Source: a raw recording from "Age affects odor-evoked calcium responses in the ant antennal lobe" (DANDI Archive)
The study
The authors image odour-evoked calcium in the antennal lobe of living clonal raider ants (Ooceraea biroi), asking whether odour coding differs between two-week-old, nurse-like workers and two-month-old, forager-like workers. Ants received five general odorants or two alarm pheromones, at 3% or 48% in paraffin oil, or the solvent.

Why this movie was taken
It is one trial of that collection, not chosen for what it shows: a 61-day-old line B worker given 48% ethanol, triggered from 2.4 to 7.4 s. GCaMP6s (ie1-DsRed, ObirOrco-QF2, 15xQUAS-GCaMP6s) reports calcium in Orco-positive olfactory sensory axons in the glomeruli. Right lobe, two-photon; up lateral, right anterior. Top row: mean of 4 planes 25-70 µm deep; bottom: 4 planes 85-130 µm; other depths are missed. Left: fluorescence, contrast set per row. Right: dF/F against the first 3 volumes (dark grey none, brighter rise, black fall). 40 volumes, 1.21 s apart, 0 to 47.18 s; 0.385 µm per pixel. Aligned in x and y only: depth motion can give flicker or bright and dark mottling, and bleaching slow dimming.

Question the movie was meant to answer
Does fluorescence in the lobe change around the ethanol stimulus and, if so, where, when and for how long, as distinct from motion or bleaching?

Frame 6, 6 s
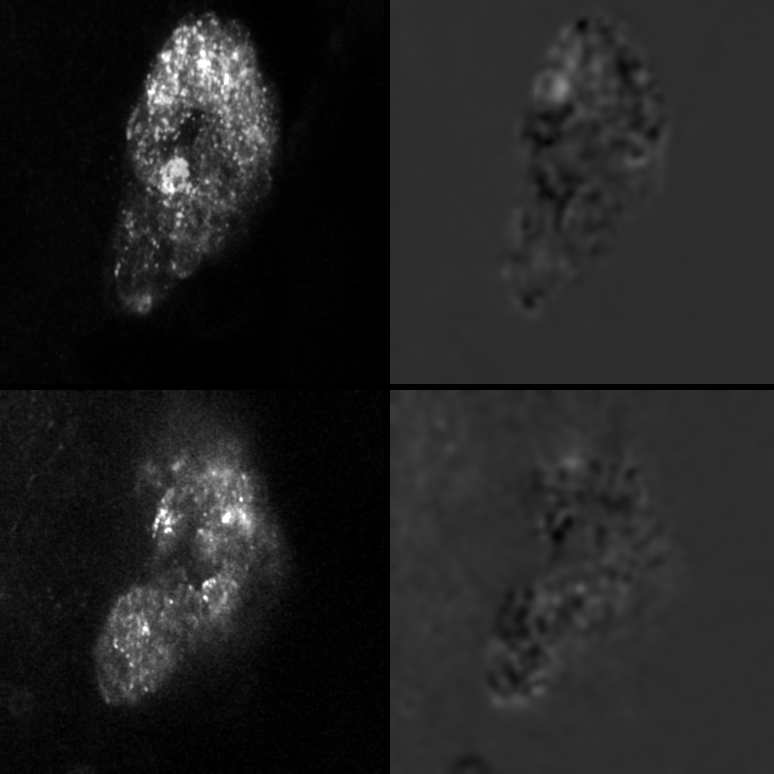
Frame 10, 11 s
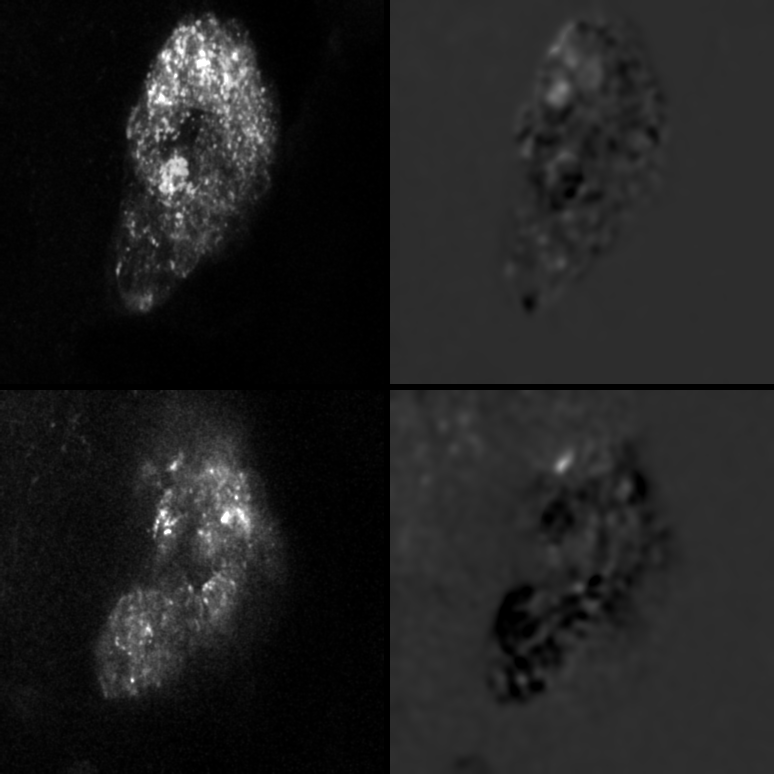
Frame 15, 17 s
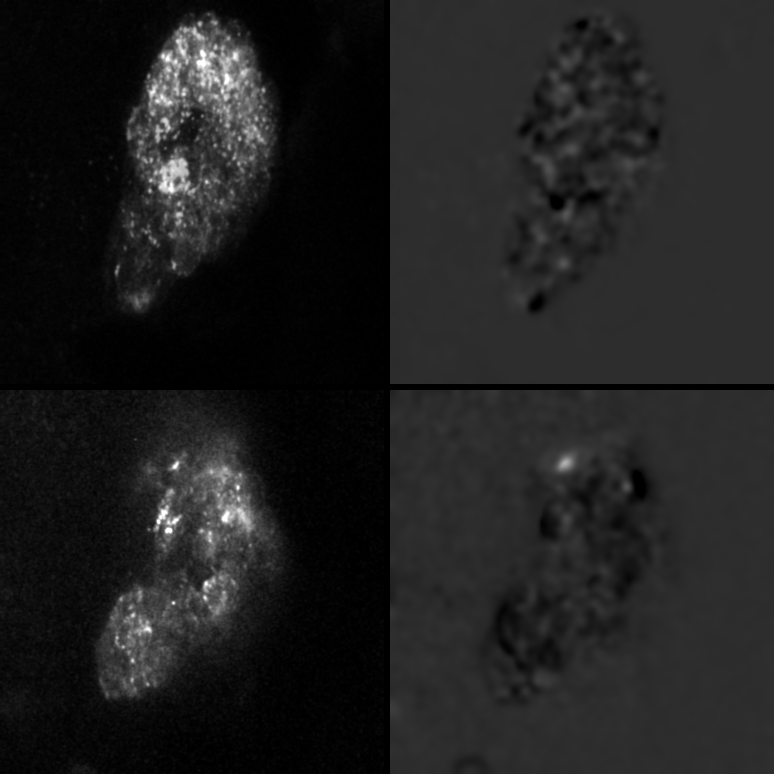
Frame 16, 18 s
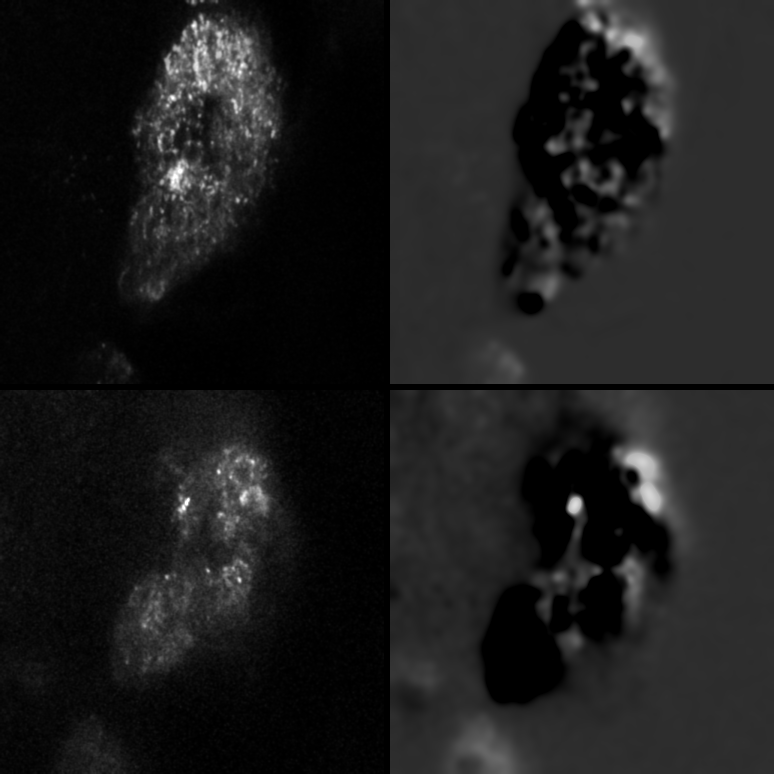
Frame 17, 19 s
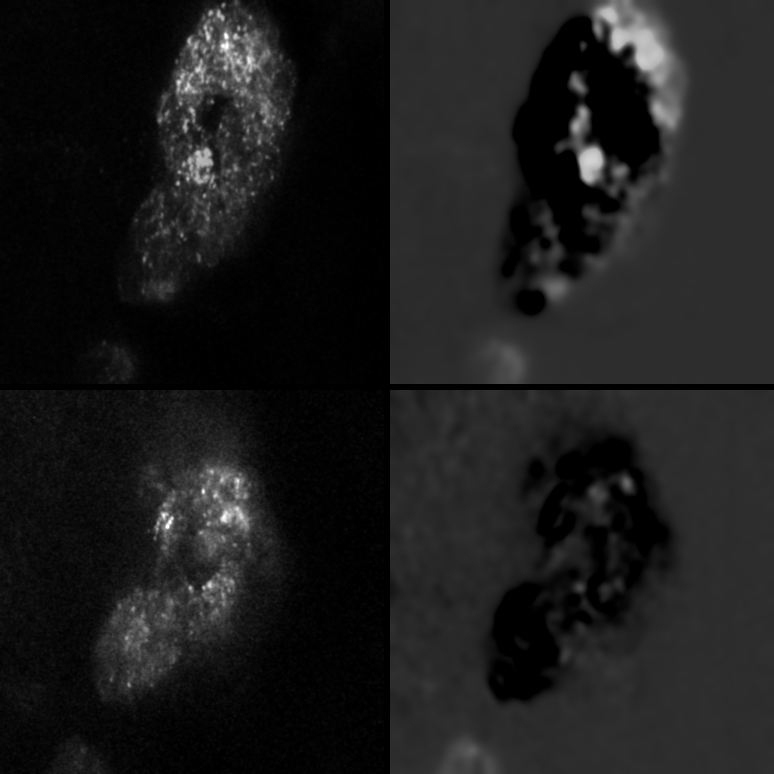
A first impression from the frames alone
Branched fibres outside the lobe give the cleanest stimulus-locked calcium signal. Seen: thin fibres with a branching, X-like shape and a faint surrounding glow brighten abruptly at 5 s, peak at 8-10 s about half again above rest, decay smoothly and are at baseline by 17 s. Their course does not follow the volume-to-volume flicker of the neuropil. According to the earlier notes, they brighten in the same volume in another ethanol trial and an isopropanol trial. The background describes the reporter only in Orco-positive axons of glomeruli, so responsive labelled processes here are unexplained. Inference: they could be sensory axons on an unusual course, other neurons with off-target driver expression, or non-neuronal cells responding to odour, airflow or the ant's own reaction.

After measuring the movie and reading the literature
Fibres outside ant smell centre respond to stimulus
In one ant, thin branched fibres beside the smell centre, where the calcium reporter is not expected, lit up in the same volume in three of three odour trials; the cell type, and whether odour, moving air or the ant's own reaction drives them, is untested.

What cannot be tested comes first: there is no solvent or clean-air movie, no stain and only 8 of 33 planes. Neither the cause of the signal nor the cell type can be decided here.

The observation is there. In this reporter line calcium signals are expected from olfactory axons in glomeruli, but a small tree of beaded fibres about 20-45 µm behind the deep part of the lobe brightens at 4.8 s, peaks at 9.7 s and is gone by 17 s. It repeats in 3 of 3 trials of this ant, at the same place and in the same volume, and more strongly in the other two: 22 to 117 and 38 to 154 units. Letting the mask follow any lateral shift leaves the jump intact in 3 of 3, while a displaced mask never exceeds 4 units.

Could the processing have produced it? The deep picture is a mean of four planes 15 µm apart, aligned only in x and y. Averaging cannot draw a branching tree, but a thin fibre sliding into a plane would look like a rise. Against this, the lobe is steady at that moment in 2 of 3 trials and a neighbouring fibre does not jump there. For it, the main trial wobbles at frame 5, the fibre window moves about 3 pixels and another fibre emerges slowly later. I put calcium at about 85%. Each volume takes 1.2 s, so lags shorter than that, and between depths, mean little.

I had argued that the fibres precede the glomeruli. An unselected count of responding lobe area supports this in 1 of 3 trials, contradicts it in isopropanol, and is unreadable in main; in rec_16043206 the fibres follow the lobe. So nothing here separates air, vibration or the ant's reaction from odour.

In other ants, faint fibres lie behind the lobe in 4 of 4, but a response is seen tentatively in 1 of 3. In rec_16043206 beaded fibres rise from frame 6 with a steady brain, yet a late, stimulus-free mask also rises there. rec_16034197 jerks at frame 5, and rec_16049014 gives no clear response.

Off-target neurons are the likeliest source, by inference. The nearest opened papers show Orco label beyond the lobe in mosquitoes, without activity. The source paper's passages read do not mention such fibres; the line's first paper could not be opened. What is new is modest: stimulus-timed signal in unexplained labelled fibres, in one ant. A solvent trial of this animal, all 33 planes and an Orco co-stain would decide.

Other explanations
1. Local depth movement bringing fibres into a plane (about 12%). For: planes 15 µm apart, local offset of about 3 px, slow drift of resting brightness, wobble in main. Against: lobe stable in 2 of 3 trials, shift-tolerant jump in 3 of 3, neighbour that does not jump.
2. Orco-positive sensory axons on another course (about 20%). For: the reporter is meant for these cells; Orco axons leave the lobe in mosquitoes. Against: branching, beaded form, weak evidence only. Timing does not exclude it.
3. Glia or other non-neuronal cells (about 15%). For: a diffuse posterior glow also rises, in deep and shallow planes, in main, isopropanol and rec_16034197. Against: thin beaded form and rise within one volume. The glow could be unresolved fibres or scatter.
4. DsRed bleed-through or autofluorescence: can explain resting visibility, not the transient.
5. Scan-onset response: resting signal is raised and falls in ethanol 2, frames 1-4, but the frame-5 jump is separate.
6. Light leak or gain: excluded by flat corners in this ant.

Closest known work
Nearest opened: PMC5063964 (passages), Orco-labelled neurons in Anopheles reach the suboesophageal zone as well as the antennal lobe. Same: Orco label outside the lobe. Differs: anatomy, mosquito, no activity. PMC11917485 (passages): Aedes orco-QF2 axons in the SEZ, and spurious, putatively glial label from a 3xP3 marker. Same: unexpected label in an Orco Q-system line. Differs: no activity, other marker.
PMC11265976 (opened): same data; fibres not described.
PMC8691435 (opened passages): clean air activates honey bee glomeruli. PMC2603598 (opened passages): airflow activates fly mushroom body. Same: air alone can drive calcium; differ in cells and place.
PMC13733831 opened, 2,027 characters only, no match. PMC3496687 (ie1 promoter) not opened.
Left as new: only that such fibres in this ant line carry a stimulus-timed signal.

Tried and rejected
Rejected: lateral movement as the cause of the jump; global light change; mask placement (33 displaced masks).
Not rejected: local depth movement; odour as the driver.
Withdrawn: that the fibres rise before the glomeruli in both ethanol trials. The spots used in a check were selected on frames 7-11, which favours late responders; the unselected area count in a check supports it only in ethanol 2.
Other ants, mask picked on frames 6, 8, 10 and read on held-out frames: rec_16043206 shallow 12-24 in frames 2 and 4, 20 in frame 5, 54-63 in frames 7 and 9; but a mask picked on its late frames also goes from 22-24 to 35-59, so this repeat is weak; its deep spot goes 17-31 to 61-87 with no late counterpart. rec_16034197 shallow 0.4 to 47 at frame 5, none late, but lobe correlation falls to 0.45. rec_16049014 masks also rise (shallow 100-108 to 131-145), with a late mask doing likewise; its stimulus-blind masks are flat. Blind masks fall at first in rec_16034197 (23 to 4.5) and show little in rec_16043206. A first registration script failed and was replaced.

